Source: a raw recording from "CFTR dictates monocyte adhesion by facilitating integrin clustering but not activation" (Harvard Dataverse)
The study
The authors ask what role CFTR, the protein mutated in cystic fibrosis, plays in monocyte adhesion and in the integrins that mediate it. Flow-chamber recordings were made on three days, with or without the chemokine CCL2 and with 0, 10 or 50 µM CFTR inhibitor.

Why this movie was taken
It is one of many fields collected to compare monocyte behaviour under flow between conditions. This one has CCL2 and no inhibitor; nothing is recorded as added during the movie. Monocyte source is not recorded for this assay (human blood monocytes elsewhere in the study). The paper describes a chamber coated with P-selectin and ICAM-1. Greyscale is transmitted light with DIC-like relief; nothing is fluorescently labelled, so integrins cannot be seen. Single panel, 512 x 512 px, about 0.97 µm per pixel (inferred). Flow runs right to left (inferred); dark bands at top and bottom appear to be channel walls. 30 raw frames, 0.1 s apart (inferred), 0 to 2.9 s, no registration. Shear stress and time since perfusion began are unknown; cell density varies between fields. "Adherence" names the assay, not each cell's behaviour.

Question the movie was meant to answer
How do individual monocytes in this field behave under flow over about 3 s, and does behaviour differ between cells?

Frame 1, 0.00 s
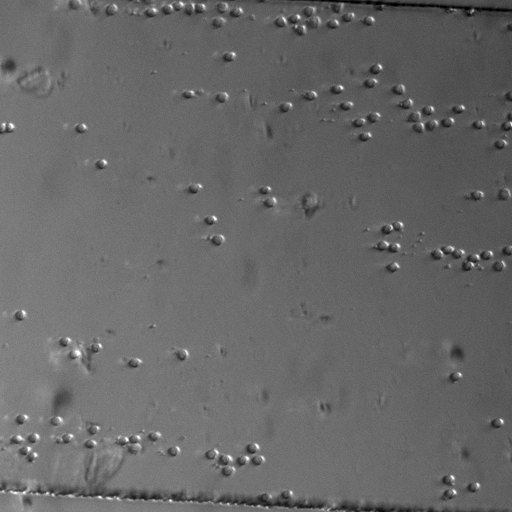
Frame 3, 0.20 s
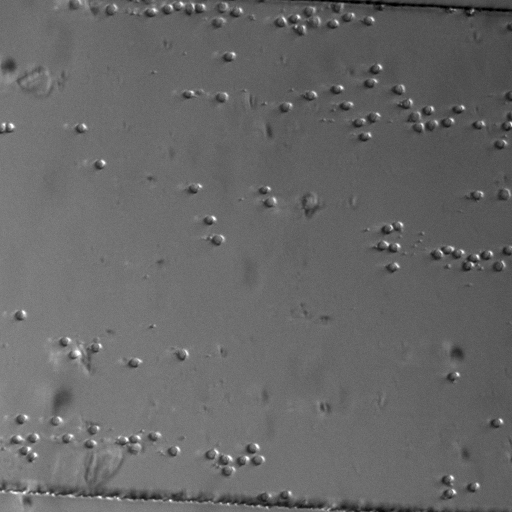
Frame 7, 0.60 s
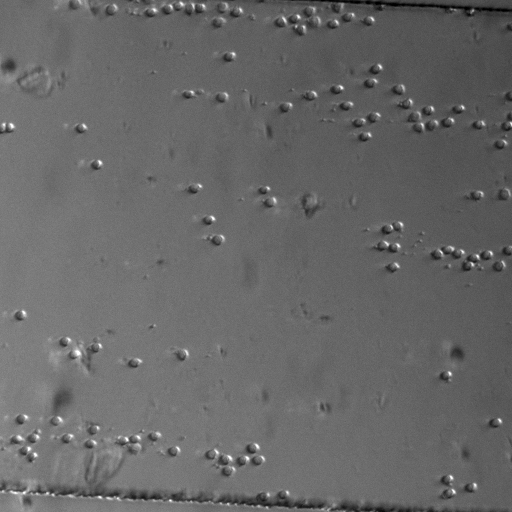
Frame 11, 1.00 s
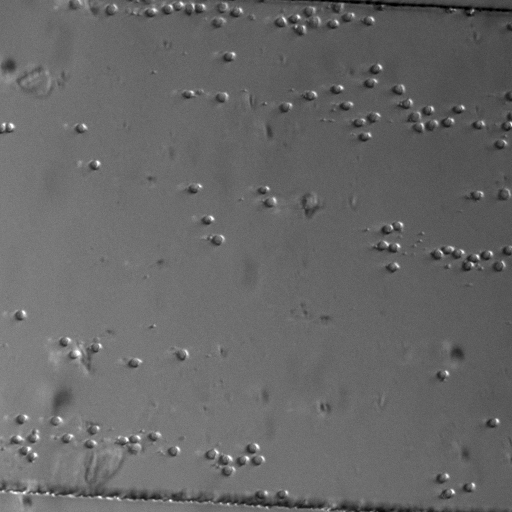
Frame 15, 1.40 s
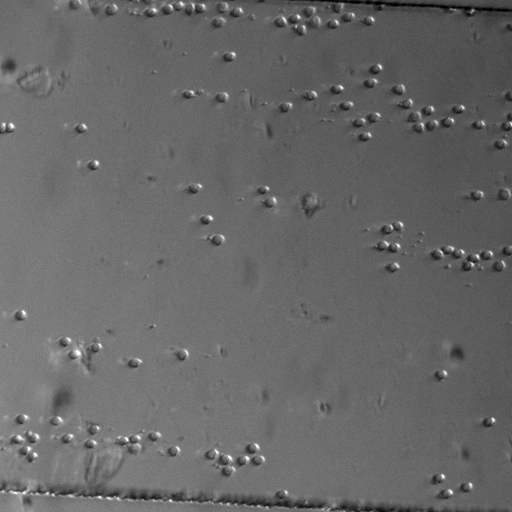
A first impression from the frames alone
Creeping monocytes are spatially clustered: essentially every cell in one sparse region moves, while dense regions hold. Seen: the lone cell, the isolated cell upstream of it, the three cells near the wall's upstream end and the two wall cells all slip or release. These are about seven of the ten movers, and I find no clear holder among them. The dozens of cells in the upper-right rows and along the upper wall show no measurable slip. The notes treat movement mainly as cell-to-cell variation, but this pattern suggests a local factor. Inference: a patch poor in ICAM-1, CCL2 or P-selectin, locally higher shear, or recent arrival could explain both the low density and the universal creep. Caveat: the region was chosen after seeing the tracks, and isolation alone fails because other solitary cells hold.

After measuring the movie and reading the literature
A corner with rolling cells but none stuck
In one bare corner of this flow chamber all seven tracked cells were moving and none was stuck, and a second movie of the same floor also shows no stuck cell there but only two moving ones, so the lasting feature is missing stuck cells while the crowd of moving cells was temporary.

Against the simplest reading first: the missing stuck cells do not by themselves explain this corner. In field 9 it also holds more moving cells than its area predicts, 7 of 10 against 2.1 (p=0.001), and 4 of 7 against 1.4 with the trio and wall pair each counted once (p=0.037, region chosen afterwards).

Monocytes on a selectin and ICAM-1 floor first roll and, with chemokine, stop. The first reader saw the moving cells of this movie gathered in one sparse corner. That is real: 7 of 7 tracked cells in the corner move, against 3 of 75 elsewhere. A scan test that corrects for choosing the region gives 0 of 3,000 shuffles, or p=0.002 collapsed; a simple pair count is not significant. Drift is negligible and frames are raw. Two movers carry specks that turn as a rolling cell would; the other eight could slip.

Field 4 shows the same floor, shifted by 140 px. Of 56 holders in the overlap, 49 are within 6 px of a cell there, against 3 by chance. The corner has no holder on either visit. These visits are not independent. The excess of movers is not repeated: 2 of 16 against 3.2 expected. So holder absence lasts, while the crowd of movers looks temporary. Recent arrival or a passing train could explain the crowd, but neither was tested.

Do rollers depend on stuck neighbours? Across fields 9, 4 and 2, 26 of 42 movers lie within 45 px of a holder, against 26.6 expected. Within 30 px there are 13 against 18.5 (p=0.058; p=0.20 allowing for cell size), and field 9 alone shows movers farther away (p=0.011, collapsed 0.47). A 25% avoidance would be missed almost half the time. Strong avoidance is excluded; mild avoidance is not.

No significant mover cluster appears in 2 of 2 other sparse CCL2 fields. Without CCL2 a crowded field is 99% mobile, so crowding alone does not hold cells. In the 50 uM field neighbours share speed, so local structure exists in some chambers.

Why holders form rows is untested. Pairs align with flow in three sparse fields, which fits recruitment near stuck cells, noted for tumour cells in PMC3281875, but also coating streaks or lane-like inflow. Only a timed series or coating images could decide.

The source paper could not be opened. What is left as new is small: a two-visit map of one floor, and a caution about choosing fields.

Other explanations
Durable ligand-poor patch (ICAM-1, CCL2 or P-selectin), about 30%; could be the cause of (a). For: 0 holders on both visits. Against: 2 visits of one corner, not independent; slow movers there imply some tethering, so P-selectin is probably present (inference); a static patch does not explain the mover excess falling from 7 to 2. Not imaged.

Arrests recruited by existing stuck cells, about 35%; could also cause (a). For: holder pairs 30-60 px apart lie within 30 degrees of flow in 63%, 54% and 47% (fields 9, 4, 2) vs 33% expected and 33% in dense field 7 (no p value computed, and fields 9 and 4 share cells). PMC3281875 notes downstream-side capture. Against: coating streaks or lane-like inflow would look the same; no capture was seen.

Recent arrival or passing train, about 45% as cause of (b). For: the excess is absent in field 4. Against: arrival times, order of the visits and interval unknown.

Higher local shear, about 7%. For: no direct support. Against: corner speeds 2.7-7.3 um/s lie within those elsewhere (up to 8.1), and shear should fall towards a side wall (established knowledge). Flow was not measured.

Low density causes rolling, about 10%. For: movers have fewer neighbours in 3 of 3 sparse fields, and crowding goes weakly with slower motion in NA field 5 (rho -0.14, p=0.02) and the inhibitor field (-0.23, p=0.001). Against: no correlation in field 7 (-0.01), and a crowded field without CCL2 is 99% mobile.

Drift, splice or display artefact: under 1%.

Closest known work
Nearest opened: PMC3281875 (passages). Same: an adherent cell changes nearby flow, and moving tumour cells tend to be captured on the downstream side of an adherent neutrophil. Differs: cell pairs, other cells, no floor map. Left as new: only a two-visit map of held and moving monocytes in one chamber, with one holder-free corner.
PMC9692129 (passages): neutrophils on P-selectin with ICAM-1; cites rolling to arrest within 30 s. Same: arrest follows rolling. Differs: no spatial analysis.
PMC13685610 (passages): monocyte rolling-to-adhesion conversion and integrin clustering. Differs: no spatial pattern in the passages.
PMC4928115 (abstract only): neutrophil microjumps when tethers break. Same: surging steps. Differs: high shear, tethers imaged.
PMC5663538 (abstract only): rolling persistence on selectins. Differs: compares cell types, not positions.

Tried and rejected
My earlier claim that missing holders alone explain the corner: narrowed, because movers are in excess there in field 9 (7 vs 2.1). Drift and repeats: excluded. Pair count at 60 px: not significant. Stage matches for field 2, field 7, NA and 50 uM: none convincing. Movers at the same spot on both visits, 0 of 9: uninformative, since they move. 7 of 56 field 9 holders lack a field 4 match; they lie 16-44 px from matched holders, none in the corner, and some by the upper wall may be missed detections. Debris and faint false detections were removed by score and by hand. Whether the speck-bearing mover in field 4 is the lone cell here is untested; acquisition order is unknown.

